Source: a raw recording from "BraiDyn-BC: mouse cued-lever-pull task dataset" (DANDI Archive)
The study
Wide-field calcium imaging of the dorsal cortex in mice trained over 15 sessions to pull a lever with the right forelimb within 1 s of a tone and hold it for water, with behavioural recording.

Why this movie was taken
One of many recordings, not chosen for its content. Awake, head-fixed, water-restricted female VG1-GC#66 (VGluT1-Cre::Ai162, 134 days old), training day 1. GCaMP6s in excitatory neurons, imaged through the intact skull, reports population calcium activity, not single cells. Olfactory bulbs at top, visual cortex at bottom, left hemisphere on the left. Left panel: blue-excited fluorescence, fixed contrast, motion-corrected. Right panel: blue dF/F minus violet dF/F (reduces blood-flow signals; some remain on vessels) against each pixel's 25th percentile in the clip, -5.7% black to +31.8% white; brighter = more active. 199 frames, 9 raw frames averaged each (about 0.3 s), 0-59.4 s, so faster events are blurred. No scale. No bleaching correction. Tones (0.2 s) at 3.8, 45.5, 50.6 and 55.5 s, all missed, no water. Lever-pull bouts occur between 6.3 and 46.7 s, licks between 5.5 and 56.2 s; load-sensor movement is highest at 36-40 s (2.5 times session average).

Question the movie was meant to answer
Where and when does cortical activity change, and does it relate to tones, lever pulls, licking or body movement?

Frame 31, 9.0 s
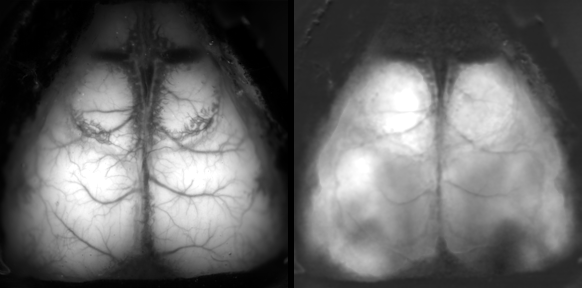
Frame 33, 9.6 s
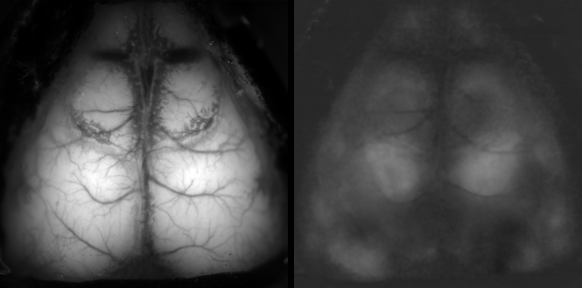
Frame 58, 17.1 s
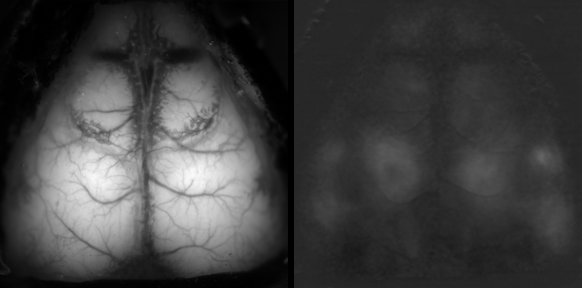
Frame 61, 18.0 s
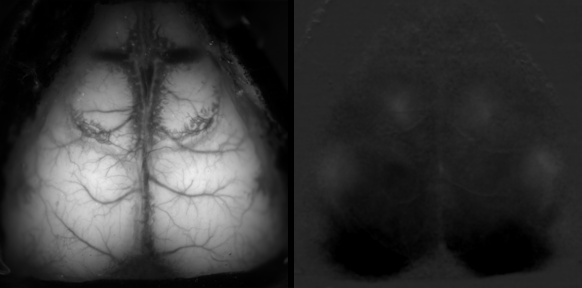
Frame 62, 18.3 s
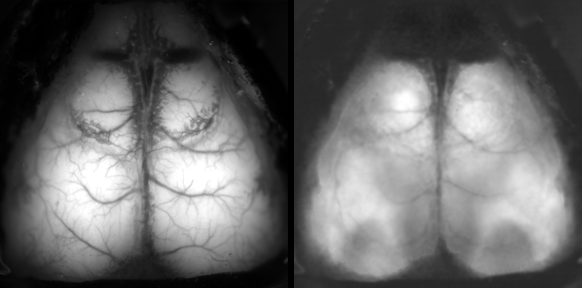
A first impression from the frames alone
Three abrupt cortex-wide bursts share a 0.3 s frame with lever-pull onset and lean left in motor cortex. Excitatory populations go from a trough, or from a modest visual-led rise at 23.7 s, to a near full-scale bilateral burst within about one averaged frame at the start of three pull bouts, and most of the signal is lost within 0.6 s. At 18.3 s it collapses while the pull continues, so the burst marks the onset and not the work. Motor cortex is stronger opposite the pulling limb (31/25, 28/25 and 22/19%). The mouse has had no reward, so a learned command is unlikely. Either a movement command recruits arousal across cortex, or an abnormal or spontaneous synchronous discharge jerks the limb. Bursts without pulls (1.5, 3.3, 52.5-52.8 s) and most pulls without bursts argue against a simple one-to-one link. 0.3 s averaging hides the order.

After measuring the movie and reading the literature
Cortex-wide flashes coincide with some lever pulls
In one-minute clips, brief flashes of activity across much of the brain's surface fell on the start of a paw pull in 3 of 7 cases in this mouse and 7 of 9 in a resting mouse, but most pulls had no flash, some flashes had no pull, and other clips showed no link, so the flashes do not look like a command to pull.

Is a sudden, nearly cortex-wide flash part of how a mouse starts to pull a lever? The evidence against comes first. In this clip 13 of 16 pulls have no flash, four of seven flashes have no pull, and with one frame of tolerance the coincidence is no better than chance (48 of 190 shifted alignments do as well). The decisive tests, unaveraged frames against lever and paw video, and electrical recording, cannot be run on these files.

The flashes themselves are plain. Mean cortical signal climbs about 21% in one frame at 9.0 and 18.3 s and about 16% over two frames at 24.0 s, with half-widths of 0.61-0.68 s. The uncorrected blue channel rises equally. The dim surround rises with them, by 3-25%, but the brighter olfactory bulbs hardly change, so scattered cortical light is likelier than a lamp flash.

Three of seven flashes fall in the exact frame of pull onset, 0.57 expected, in none of 190 shifts. Stronger evidence comes from a different mouse at rest before lever training: seven of nine flashes within a frame of a pull, 2.1 expected, again none of 190 shifts, with and without violet correction. In the other four movies, two of them the same mouse on later days, it is one of ten. The replication thus rests on one movie.

The left lean is seen in the three pull flashes (ratios 1.06-1.17) and not in four others (0.93-1.01), but at 9.0 s it covers the hemisphere, and it does not distinguish pull flashes in the resting mouse. It does not establish a limb command. Nor does the 'no reward' argument hold: about two minutes of session preceded the clip.

I favour a movement- or arousal-linked transient accompanying some pulls. Varied maps support this (no pair of 21 reaches r=0.85); modest body movement at the three burst pulls speaks against it. The source paper describes averaged cortex-wide activity at pull onset, so what remains is the event-by-event dissociation.

One rival deserves checking. Steinmetz and colleagues described large, brief, bilateral epileptiform events in some GCaMP6 mice. Size and rate match, and 10 of 36 map pairs in the resting mouse are closely alike. But the dataset's authors report none, Steinmetz saw no obvious behavioural sign, and simulation shows that 0.3 s averaging makes sources of 0.05-0.4 s look similarly wide. I put this rival at 0.14; full-session 30 Hz data could test it.

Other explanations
(1) Chance coincidence in the main clip: about 0.2. FOR: 48 of 190 shifts match at +/-1 frame; post hoc choice. AGAINST: exact frame 0 of 190; 7 of 9 in the resting mouse.

(2) Epileptiform-like synchronous discharge, perhaps jerking the limb: about 0.14. FOR: >10% dF/F, bilateral, 7-9 per minute, dips below baseline afterwards; in rec_16130814 10 of 36 map pairs have r>=0.85 and frontal prominences of 28-49% at 0.5-0.6 s for 6 of 7. AGAINST: in the main movie 0 of 21 pairs; even in rec_16130814 median r is 0.51; no wide gap from ordinary peaks in the main cortex-mean trace (16.1 then 14.3%); the authors report none; Steinmetz reports no obvious behavioural manifestation; no LFP. Width is no evidence: simulated sources of 0.05-0.4 s all give similar widths after averaging and indicator decay (0.59-0.79 s with 0.45 s decay).

(3) Specific pull command: about 0.05. FOR: modest left lean in 3 of 3 pull bursts here. AGAINST: whole cortex, 13 of 16 pulls lack it, lean covers the hemisphere at 9.0 s and is absent in the replicate.

(4) Motion, light or blood-flow artefact: about 0.01. Blue-only match, <=0.12 px at bursts, bulbs nearly unchanged. Against this dismissal: surround rises 3-25% and burst-shift r=0.39.

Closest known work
Nearest: PMC12307678 (opened), same dataset: pull-aligned activity across many areas. Left as new: the per-event count (flashes with 3 of 16 and 7 of 16 pulls) and flashes without pulls.

PMC5604087 Steinmetz 2017 (opened): brief >10% dF/F bilateral events at 0.1-0.5 Hz, mostly anterolateral, in some GCaMP6 lines. Same: size and rate. Differs: stereotyped, LFP evidence, no obvious behavioural manifestation. Ai162 is not in the incidence table read; Slc17a7-Cre;Camk2a-tTA;Ai93 was 1 of 5.

PMC9671502 Mitelut 2022 (opened by passages): self-initiated lever pulls decodable from widespread cortex seconds before; Ai93/Ai94; no such flashes in the passages read.

PMC12871110 (opened by passages): widefield motifs around spontaneous forepaw movement, GCaMP7f.

Musall 2019 and Stringer 2019 (cited by the source, not opened): leads only. Daigle 2018 PMC6086366: not available.

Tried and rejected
General pull response: 13 of 16 pulls (main) and 9 of 16 (rec_16130814) lack a burst within one frame. Lick onset instead of pull: main 1 of 7 at either tolerance (no excess); rec_16130814 3 of 9 within one frame against 1.1 expected (18 of 190 shifts), weaker than pulls but not excluded. Left lean as a general signature: in rec_16130814 pull bursts are left-larger in 5 of 7 but by 3-10% only, and both non-pull bursts are left-larger too (30.8/29.3, 29.2/24.7). Burst size: frontal prominence larger with pulls in main (34, 31, 24 against 23, 19, 18), overlapping in rec_16130814. Thresholds of 1.5-2.5 SD keep the exact-frame excess in both mice; at +/-1 frame main is never significant. Sub-frame onset fits cannot decide order. Corrected from my first version: the surround is not steady, and the range of map similarity in the main movie was given too narrow.

AVERAGING AND EXCERPTING. The 9-frame average cannot create the flashes, which are far above frame noise, but it sets the one-frame rise and much of the 0.6 s width and hides order. The 25th-percentile baseline affects absolute percentages and dips below zero. The one-minute excerpt limits the counts and may not represent the session.

